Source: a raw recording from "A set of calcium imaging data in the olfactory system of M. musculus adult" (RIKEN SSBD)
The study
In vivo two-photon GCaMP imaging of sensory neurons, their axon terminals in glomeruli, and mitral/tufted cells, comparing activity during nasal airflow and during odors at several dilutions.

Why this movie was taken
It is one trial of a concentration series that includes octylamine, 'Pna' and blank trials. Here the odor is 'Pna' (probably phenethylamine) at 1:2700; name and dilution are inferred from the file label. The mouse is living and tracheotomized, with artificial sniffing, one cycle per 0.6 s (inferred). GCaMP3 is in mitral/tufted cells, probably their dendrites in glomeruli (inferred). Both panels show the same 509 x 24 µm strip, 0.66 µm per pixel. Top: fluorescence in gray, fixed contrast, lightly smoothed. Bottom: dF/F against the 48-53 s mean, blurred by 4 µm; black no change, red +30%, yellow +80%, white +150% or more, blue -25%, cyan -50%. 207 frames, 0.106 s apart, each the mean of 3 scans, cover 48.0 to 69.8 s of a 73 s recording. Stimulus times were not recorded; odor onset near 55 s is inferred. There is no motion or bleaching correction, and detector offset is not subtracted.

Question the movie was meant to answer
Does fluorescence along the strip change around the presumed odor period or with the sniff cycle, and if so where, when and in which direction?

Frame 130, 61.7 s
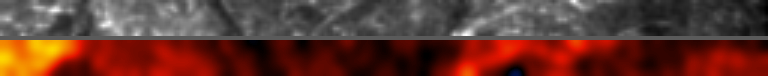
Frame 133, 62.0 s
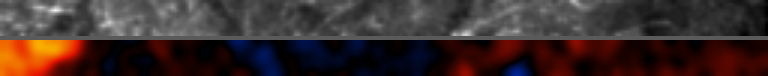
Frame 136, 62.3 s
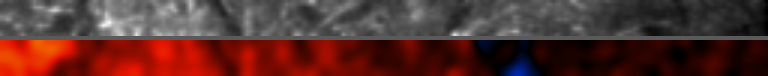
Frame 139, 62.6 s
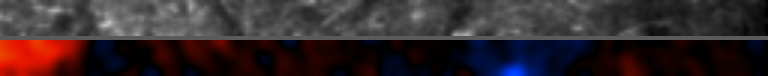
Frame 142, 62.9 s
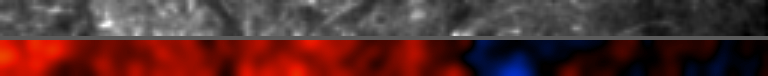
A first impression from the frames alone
A normally airflow-paced patch swings to at least twice its usual pre-odor peak just as the main responder loses its drive. Seen: the broad patch, which never exceeded about 12% above baseline before odor, reaches about 19% at 61.7 s, 23% at 62.3 s and 18% at 62.9 s, with troughs now at or above baseline instead of 8-10% below. Over the same sniffs the main responder falls from about 39% to baseline. The excess rides on the sniff rhythm rather than replacing it. The notes find similar brightening in three other odor trials and not in a blank. Inference: release from odor-driven inhibition, an odor-off excitation passed on within the bulb, or weak late sensory input as concentration falls. The shallow troughs suggest a slow depolarization beneath normal volleys.

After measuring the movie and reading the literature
Quiet smell-map patch brightens after odor ends
In one mouse's olfactory bulb, a patch that flickers with each artificial sniff glowed brighter than usual around the presumed end of odor in all four odor trials but not in the one blank trial, which resembles known 'odor-off' responses; its cause was not tested.

Unrun tests come first. Odor duration never varies, stimulus and airflow are unrecorded, terminals of this patch are not available, and each condition has one trial in one mouse. Cause therefore stays untested.

The patch, presumed mitral/tufted dendrites, follows the artificial sniff (0.599 s). Before odor its peaks average 7.8% and never exceed 11.9%. Around the presumed odor end three successive peaks reached 18.7, 23.3 and 17.8%; 3 of 3 exceed all 56 baseline peaks pooled over five trials, and 4 of 4 sub-strips agree. Over the same sniffs the main responder fell from 39% to zero. The observation is confirmed.

The change is mostly in the mean, from -4.4 to +10.1%, against a pre-odor span of -3.1 to +2.4%. Sniff amplitude went from 6.0, below its pre-odor span, back into it (9.5; span 6.5-9.9). 'Slow excess beneath normal volleys' describes the signal; depolarization is inferred.

The patch is raised afterwards in 4 of 4 odor trials, counting this one, and 0 of 1 blank. Two of the four are confounded by a rise already under way. Amplitude was reduced late in odor in 4 of 4 and not in the blank, the best sign of odor-driven suppression.

Several measurements went against the release account. The mean was not reliably lowered here: -2.0% lies inside the pre-odor span and -4.4% inside the blank's drift. Early mean was clearly low in only 2 of 4. The first enlarged sniff began while the main responder still stood at about 20, 36 or 75% in three trials. The blank patch produced one 14.8% peak near 55.1 s with a far-edge flash, and another flash came 5.93 s later, so valve or flow changes may contribute to a first sniff, though the blank patch had no rise at 61-63 s.

Processing is an unlikely cause: lateral shift is at most 0.40 µm, saturation negligible, and averaging or blur cannot make a rise lasting several sniffs. Axial motion and events outside the excerpt are unchecked. Recovery of relative amplitude is sensitive to unknown detector offset in two trials.

OFF excitation within the bulb remains the best single account (about 45%), then slow sensory drive (30%), peripheral relief (12%) and flow transient (10%). The source paper was not found. The nearest known result, PMC13066794, already reports OFF responses and rebound of suppressed mitral/tufted glomeruli; PMC3578271 shows offset locking in juxtaglomerular cells. What may be new is only the separation of raised mean from sniff-paced part, in one animal.

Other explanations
1) Late or slow sensory drive (lingering odor, slow receptors, relief of receptor block), about 30%. For: near responder outlasts the main one by 4-5 s; the patch is excited late in odor at octylamine 1:900 (peak 24% by 60.6 s) and rises at Pna 1:8100 (late mean 7.2%). Against: here no ramp before 61 s (cycle mean -3.1, then +7.8, +12.7%).
2) Peripheral: relief of odor-suppressed sensory neurons, about 12%. Reduced sniff amplitude in 4 of 4 fits it as well as bulbar inhibition. Untestable here.
3) Valve or flow transient, about 10% as the whole cause, more likely as a helper of the first sniff. For: the far-edge flash coincides with the first enlarged patch sniff in 3 of 4 odor trials and octylamine 1:900 also flashes; the blank flashes at 55.10 and 61.03 s (7.8 and 6.8%, z 4.2 and 3.7), and the blank patch gave one peak of 14.8% near 55.1 s, above the 12.9% baseline maximum. Against: at 61 s the blank patch peaked at only 6.2%, and its mean stayed at -3.6% while odor trials were raised for several sniffs.
4) Motion, focus, bleaching, scatter or display, about 3%. Against: shift up to 0.40 µm, bright tissue only, near responder at 37-61% while the patch swings from -10 to +19%. Axial motion not excluded.

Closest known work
Nearest: PMC13066794 (passages opened), 2026: two-photon GCaMP6f of mitral/tufted glomerular dendrites in mice, 5-s odors; OFF patterns anticorrelated with ON, rebound excitation of glomeruli suppressed during odor, release of inhibition proposed. Same compartment, sign and timing. Left as possibly new: decomposition of the OFF excess into a raised mean and a sniff-locked part under artificial sniffing; not seen in the passages read, but the paper was not read in full.
PMC3578271 (passages opened), 2013: OFF responses in 2% of responding glomerular regions and 3% of cells, offset locking proved by varied duration, rebound in 4 of 7 inhibited neurons. Differs: bulk dye, juxtaglomerular cells.
PMC8059884 (passages opened), 2021: slow or prolonged glutamate input, and MT suppression nearly always with suppressed input; supports the input-side rivals.
PMC11908152 (passages opened), 2025: MT glomeruli going from suppression to excitation with concentration; no OFF test in passages read.
PMC3610170 (passages opened), 2013: apparent offset responses from sniff bursts; here the sniff period is fixed.
PMC6597857 (passages opened), 2019: artificial inhalation and suppression; no OFF rebound in passages read.

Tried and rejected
Scatter from near responder: rejected. Lateral motion: at most 0.40 µm. Duplicates/saturation: none, 0.05%. Enlarged sniff amplitude as main cause: not supported, within pre-odor span. Patch-only event: rejected, middle region joins. Suppressed mean in this trial: not established. Detector offset: assuming 20% or 40% of baseline is offset, recovery of relative amplitude holds here (0.107/0.079/0.105 and 0.142/0.108/0.135, pre/late/post) but is incomplete in Pna 1:8100 and, at 40%, octylamine 1:900 (0.138, 0.090, 0.121); gray-panel dF/F is about 1.5 times larger, so absolute sizes are uncertain. Automatic 'steepest fall' timing picked sniff troughs and was not used. First motion script failed, rerun.
Could processing create it? Averaging 3 scans and 4 µm blur cannot make a multi-sniff rise; they soften peaks equally throughout. The decoded panel depends on the 48-53 s baseline, but the gray panel shows the same rise. The excerpt omits 0-48 s and 70-73 s, so spontaneous surges there are unchecked. A single plane hides axial motion.

